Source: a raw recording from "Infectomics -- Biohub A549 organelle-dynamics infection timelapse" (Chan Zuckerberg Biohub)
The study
Live A549 human lung adenocarcinoma cells carrying fluorescent reporters are imaged in 3D over time on Mantis, a combined label-free and light-sheet microscope. With this marker, 81 fields each were filmed of uninfected cells (well B2), dengue virus at MOI 5 (B3) and Zika virus at MOI 5 (B4).

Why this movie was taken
It is one of the dengue fields in a systematic collection on organelle dynamics during infection; it was not chosen for what it shows and may be uneventful. Left panel: fluorescence, green = CAAX-mScarlet (plasma membrane), magenta = H2B-IFP (nucleus). Right panel: label-free phase of the same field, one plane. There are 11 frames, 120 min apart, from 5 h to 25 h after infection (taking the archive's 'hours post perturbation' as the first frame); 0.260 µm per pixel. No channel reports which cells are infected. Fluorescence is a projection that may not span the cells' whole depth, shown at gamma 0.7 with fixed contrast; the brightest parts can saturate. Bleaching, drift and focus are uncorrected. Fields of one well can overlap, so they are not independent replicates.

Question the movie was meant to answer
What, if anything, changes in the cells' membranes, nuclei, shape, position or number between 5 h and 25 h after dengue virus was added, and does it differ from uninfected fields?

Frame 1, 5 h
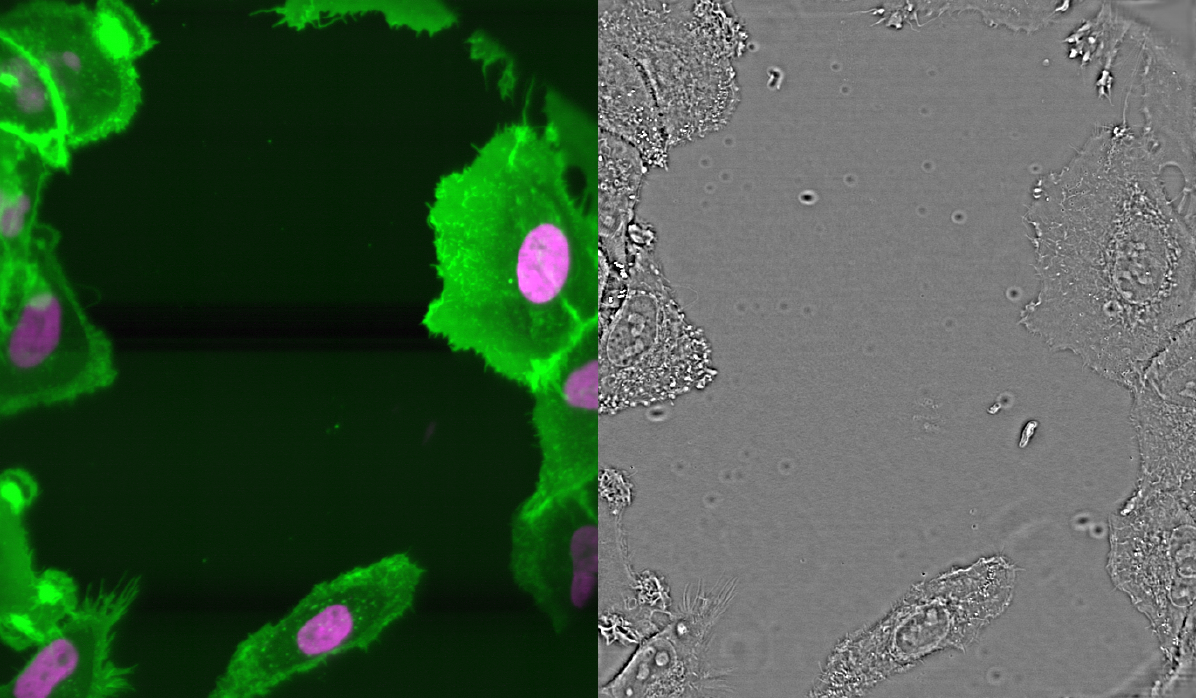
A549 cells are lung-adenocarcinoma epithelial cells that spread on the substrate, join into loose islands and crawl by actin-driven protrusion. The CAAX lipid anchor holds mScarlet in the inner leaflet of the plasma membrane, with some on internal membranes, so it outlines ruffles, filopodia and contacts; H2B-IFP marks chromatin and would reveal mitosis or nuclear collapse. From other work, dengue virus enters by endocytosis, fuses from acidified endosomes and replicates on remodelled ER, with new virions typically released many hours later. The experiment asks whether that hidden cycle alters cell shape, movement, division or survival.

At 5 h the cells look viable and in interphase: nuclei are smooth ovals, phase shows nucleoli in several, and no condensed chromosomes are visible. The culture is sparse, with cells around a wide bare area they could migrate or divide into. The large cell on the right is broadly spread with a spiky margin, while the lone lower cell is elongated, perhaps polarized for migration, and carries CAAX puncta that are probably endosomes. A lower-left cell bears a comb of thin fibres, either filopodia or retraction fibres. Bright rounded membrane folds on the left-hand cells may be ruffles or blebs; uninfected A549 cells make both, so nothing here identifies infection.

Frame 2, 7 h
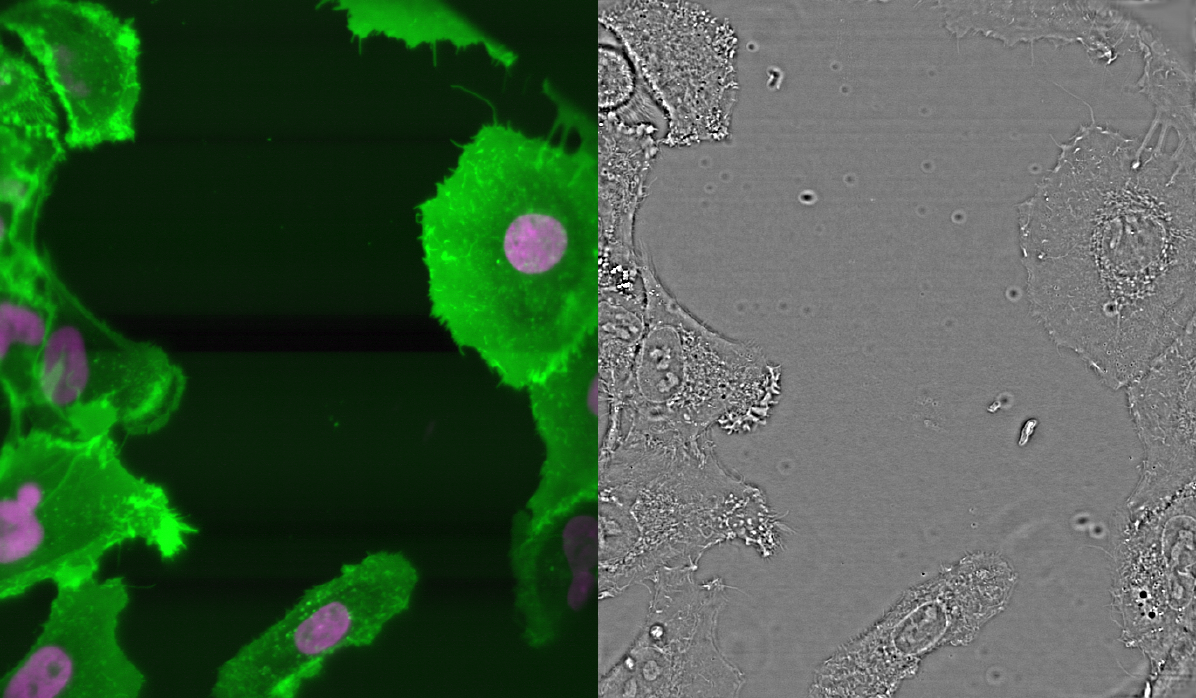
The left-hand cells are now pushing into the bare area, as epithelial cells do at a free edge, where Arp2/3-driven actin growth probably extends the membrane and new adhesions hold it. The middle-left cell has advanced its front by roughly 18 µm, and CAAX and phase both show curved ruffles at that front. Below it, a second cell has spread into view behind a spiky, folded leading edge, touching its neighbours on both sides. Its H2B nucleus is lobed with a rounded bud, perhaps a pre-existing irregularity in this aneuploid line or two overlapping nuclei; it is not evidence of death.

The upper-left cell's bright rounded folds have gone, which favours transient ruffles. Beside it, at the field edge, a neighbour has rounded up and pulled away, leaving fibres across the new gap; this could be mitotic rounding or a brief detachment, but its chromatin is cut off by the edge. The large right-hand cell stays spread while its nucleus has become rounder without condensing, probably by changed tension or orientation. The elongated lower cell has barely moved, so its shape did not predict rapid migration. No completed division or death is visible, and this motility needs no viral explanation.

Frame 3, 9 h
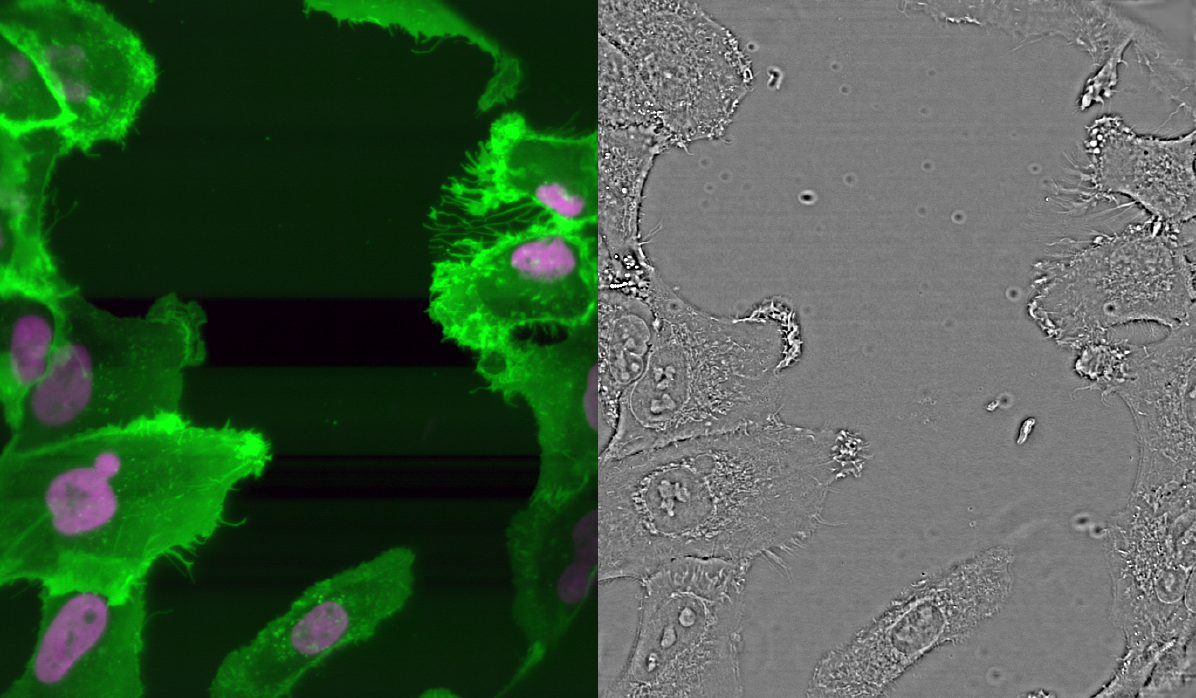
The large right-hand cell has almost certainly divided: two smaller cells, each with a compact, H2B-bright nucleus, now occupy its footprint. Mitosis in cultured epithelial cells typically takes about an hour, so rounding, chromosome segregation and cleavage could all fall between frames. The daughters are already respreading, with CAAX-rich ruffles at their margins; the long fibres at their outer edges are probably retraction fibres left when the mother rounded up, or new filopodia. The rounder nucleus at 7 h, which I put down to tension or orientation, may instead have been preparing for mitosis. This cell could still complete division, but its infection status is unknown.

On the left, the cell with the budded nucleus has carried its nucleus forward by roughly 20 µm and its front by at least as much, so it is translocating rather than only spreading. Its bud now joins one main nucleus by a narrow neck, favouring a nuclear bud over overlapping nuclei. Its upper neighbour keeps ruffling, and the elongated cell remains nearly stationary. At the upper-left edge the rounded cell has spread again and closed its gap, so its rounding was reversible or a division.

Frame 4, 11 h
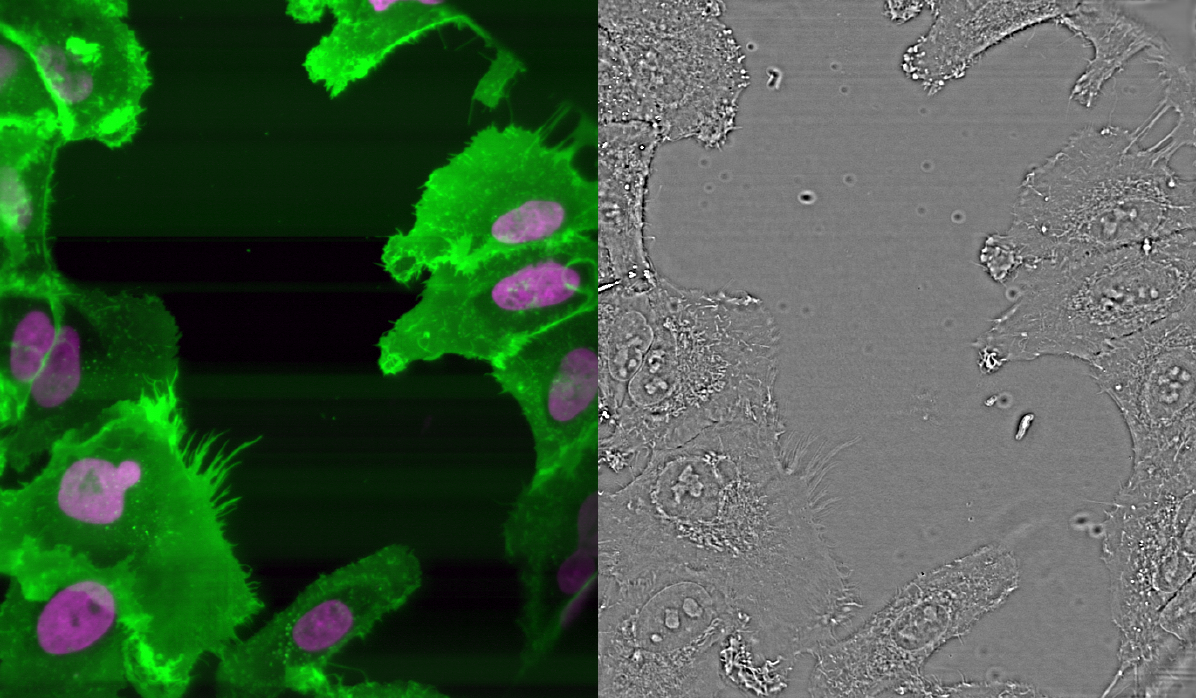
The two daughters on the right have re-entered interphase and become migratory. Their compact nuclei have relaxed into larger ovals with nucleoli visible in phase, and each cell has flattened. Each has also pushed a ruffle-tipped protrusion roughly 10 µm or more into the bare area, while the two remain joined along a CAAX-rich contact. The cell below has brought its nucleus, until now cut by the field edge, fully into view, and another cell advances from the top, so the right-hand island is probably spreading as a loose sheet.

The budded cell has changed direction. It has withdrawn its pointed front, leaving long fibres aimed at the former tip, so these are most likely retraction fibres. It now extends a broad lamella toward the elongated cell, while its main nucleus has barely moved and the bud has swung around it, suggesting nuclear rotation. Its upper neighbour has lost its ruffle with little net advance. Such protrusion and retraction cycles, probably driven by shifting Rac and Rho activity, are ordinary motility; no death or virus-specific change is visible.

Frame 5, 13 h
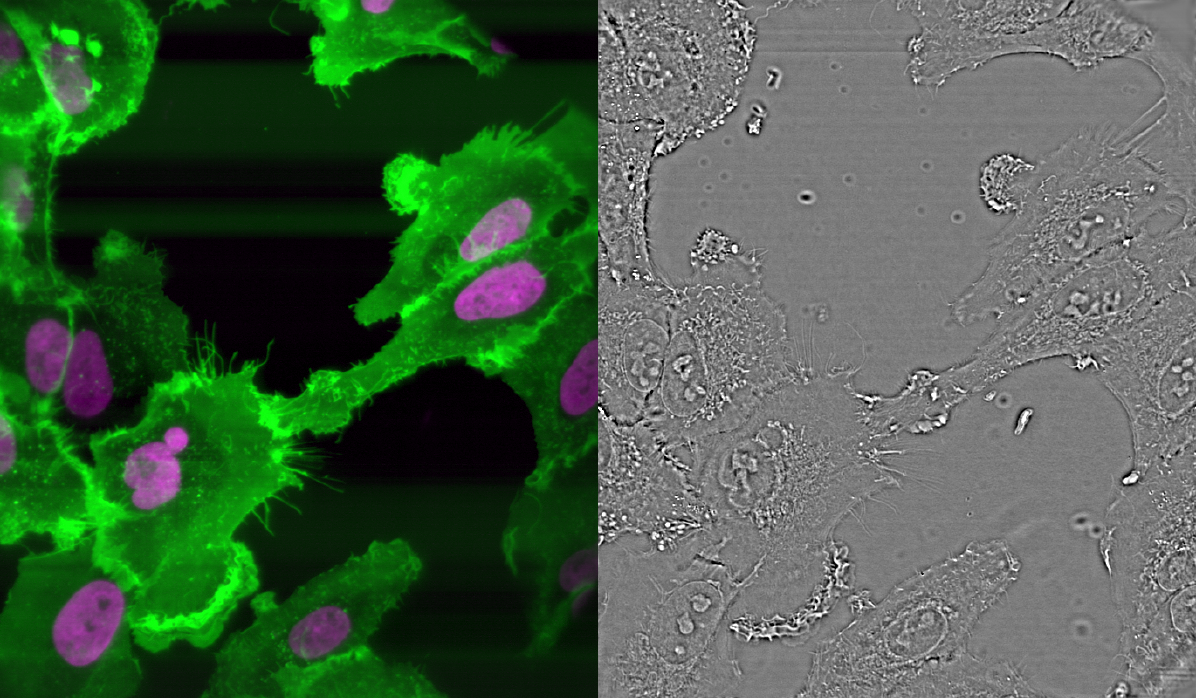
The gap between the two islands has been bridged: the lower daughter has sent a long protrusion roughly 30 µm further, and its spread, fibre-rich tip now touches the budded cell. CAAX is bright where they meet, from overlapping or folded membrane; whether cadherin junctions are forming there cannot be told. Both daughters' nuclei have followed by only about 8 to 9 µm, so protrusion is outrunning cell-body movement. The upper daughter keeps its ruffled lobe and has added a second, flatter protrusion below it.

The budded cell also helped close the gap, carrying its nucleus about 16 µm toward the daughters over ground where its fibres had lain. Its turn toward the elongated cell was therefore short-lived: that lamella has stopped advancing and its edge is folded into a thick ruffle, probably from weak adhesion. The bud remains attached, though the main nucleus is more lobed, perhaps deformed by cytoskeletal forces. No mitosis or death is visible, and ordinary gap closure explains these changes.

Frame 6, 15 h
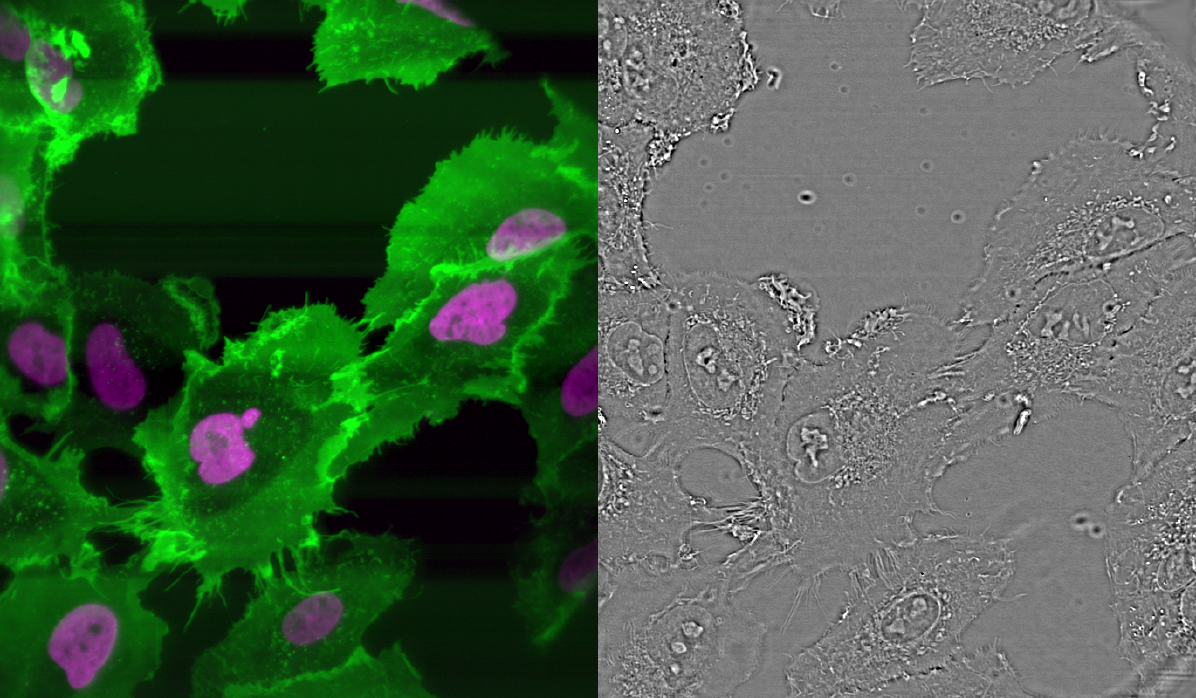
The two islands are now joined across a broad front: the lower daughter's narrow bridge has widened into a sheet that meets the budded cell along a long, CAAX-rich, interdigitated edge, and its nucleus has followed by about 9 µm. Persistence over 2 h makes this more than a passing touch, though junction proteins remain unseen.

The budded cell has carried its nucleus about 19 µm toward the daughters and opened a new ruffled lamella into the upper bare area. Its lower lamella has withdrawn, leaving thin fibres toward the elongated cell, which fits the weak adhesion suggested earlier. Gaps crossed by fibres have opened behind it, so contacts with its left-hand neighbours are probably stretching as actomyosin pulls the rear in. The bud persists but looks smaller, from changed orientation or partial return of chromatin.

The upper daughter has replaced its ruffled lobe with a flat, fan-shaped lamella, yet its nucleus moved about 7 µm away from the gap: spreading without net advance. No mitosis, death or clear infection effect is visible.

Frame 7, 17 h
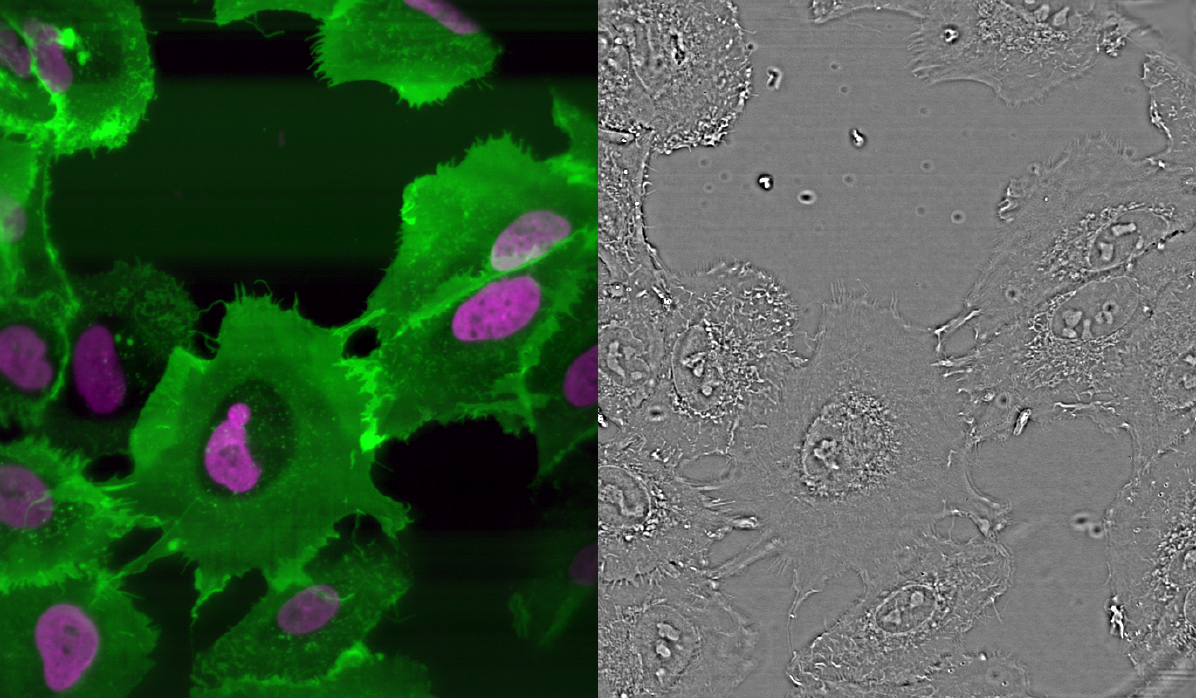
The budded cell has switched from directed migration to spreading in all directions. Its lamella is now flat and broad on every side, most of its ruffles and side fibres are gone, and its nucleus moved only about 4 µm, against 19 µm in the last interval. Contacts on several sides may be suppressing its polarity. Phase shows its granular organelles gathered into a compact zone beside the nucleus, which is now narrow and indented on that side, perhaps pressed by this cluster. Dengue is known to remodel perinuclear ER, but centrosome, Golgi and endosome clustering in a spread cell could look the same. The bud is again distinct and no smaller, so partial return of chromatin now seems unlikely.

The bridge is under strain: the lower daughter has withdrawn part of its sheet, its nucleus has retreated about 5 µm, and a small hole has opened above the remaining CAAX-rich contact. The neighbour on the left has lost its ruffle without advancing. No mitosis or death is visible.

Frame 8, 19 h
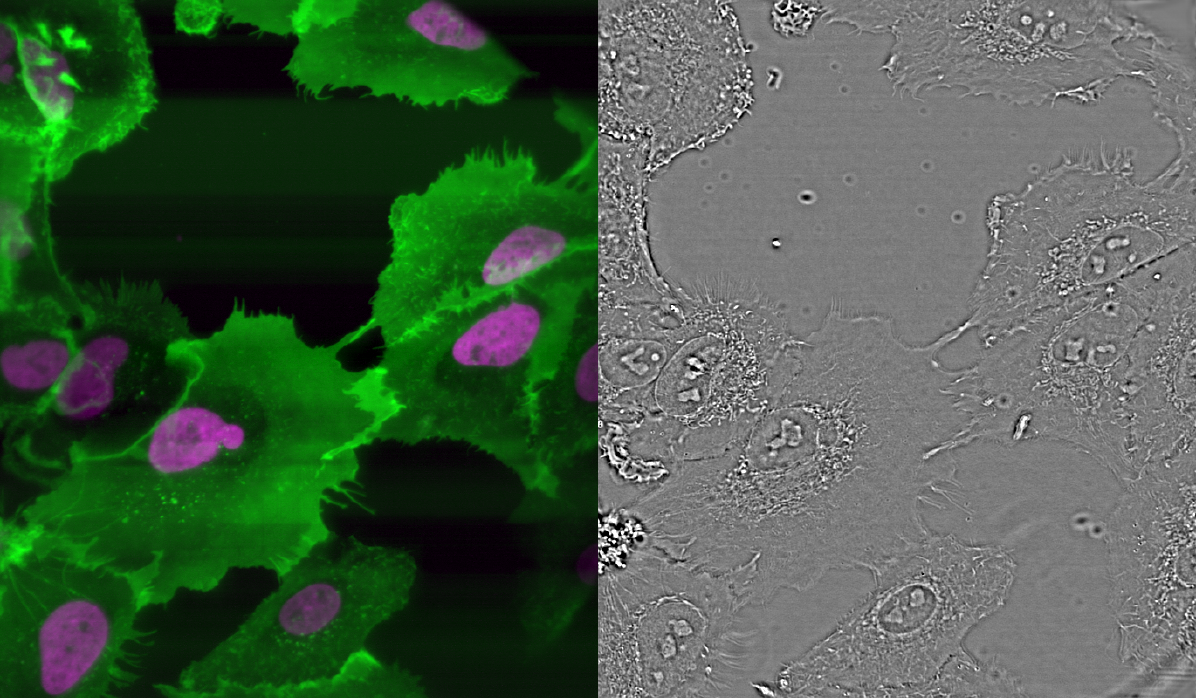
The budded cell has repolarized toward its left-hand neighbours, so the all-round spreading at 17 h was a pause. Its lamella now covers ground where the cell to its lower left lay, its nucleus has followed by roughly 12 µm, and fibres trail from its withdrawn lower-right margin. That neighbour, whose interphase nucleus was in view at 17 h, has pulled back to the field edge, leaving long fibres, a CAAX-rich patch and a dense granular mass in phase. With no nucleus now in view, rounding for mitosis, death or simple retraction cannot be told apart. Losing this contact may have freed the budded cell to spread that way, though the order is unseen.

The budded nucleus has become broader and lost its indentation as the organelle cluster loosened into a band around it. This reversal favours cytoskeletal crowding over lasting dengue remodelling. The bud remains and has swung round again.

The bridge still holds beside its small hole. The budded cell's upper neighbour now has a kidney-shaped nucleus, pressed against the next nucleus on its outer side and dented on the inner side, where its own granular organelles are packed; crowding by organelles again looks the likeliest cause.

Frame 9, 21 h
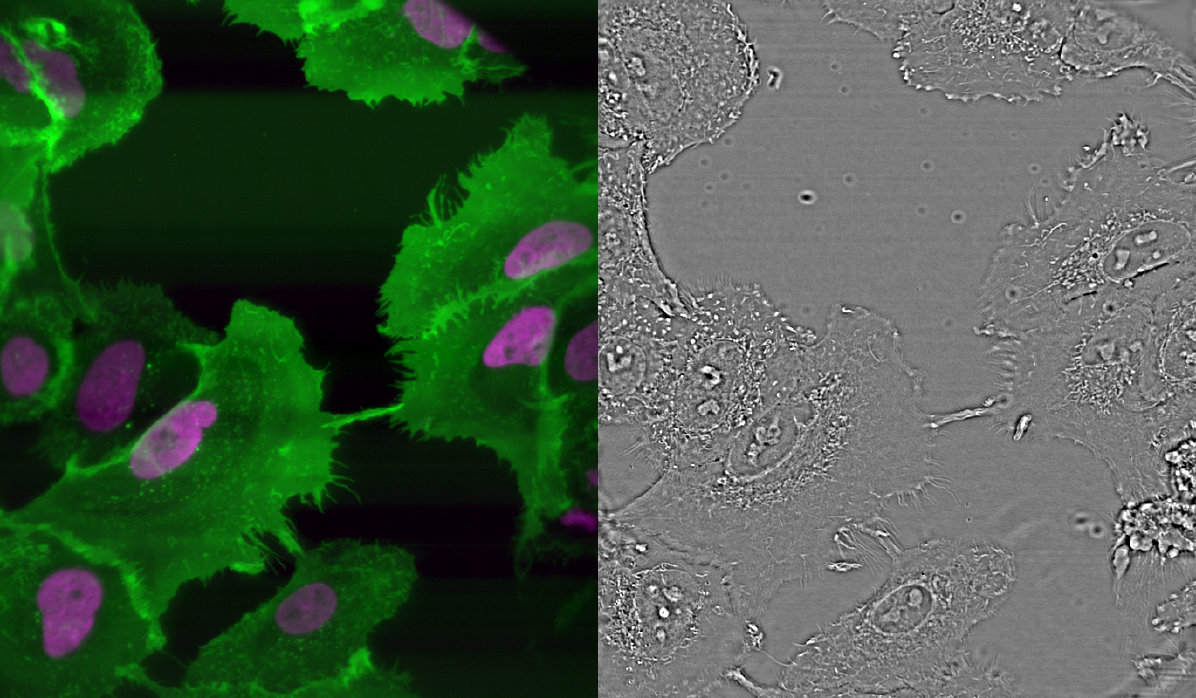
The bridge between the islands is failing: the broad contact seen at 19 h is down to one taut, CAAX-rich tether. Both sides have withdrawn, the budded cell by roughly 10 µm or more at its edge, and both now bear short, probably retraction, fibres. This points to contractility outpulling weak adhesion, and the contact never became a stable junction. Both daughters' nuclei have moved about 6 µm away from the gap; the lower one is flattened beside an incoming neighbour's nucleus, while the upper daughter extends a new pointed protrusion along the free edge.

The budded nucleus is narrower and its bud less distinct, possibly from rotation. Its upper neighbour's nucleus is oval again and clear of the next one, so that deformation was reversible. At the left edge the dense granular mass has gone and flat membrane lies there, so the mass either respread or moved out of view.

At the lower-right edge, a cell has most likely been caught dividing. H2B forms two compact, bright, irregular masses about 11 µm apart, and phase shows refractile, blebbing bodies with a cleft and retraction fibres. Separating chromosome sets fit late anaphase or telophase, in which membrane blebbing is common; early death remains possible because the field edge cuts the cell. Neither would identify dengue.

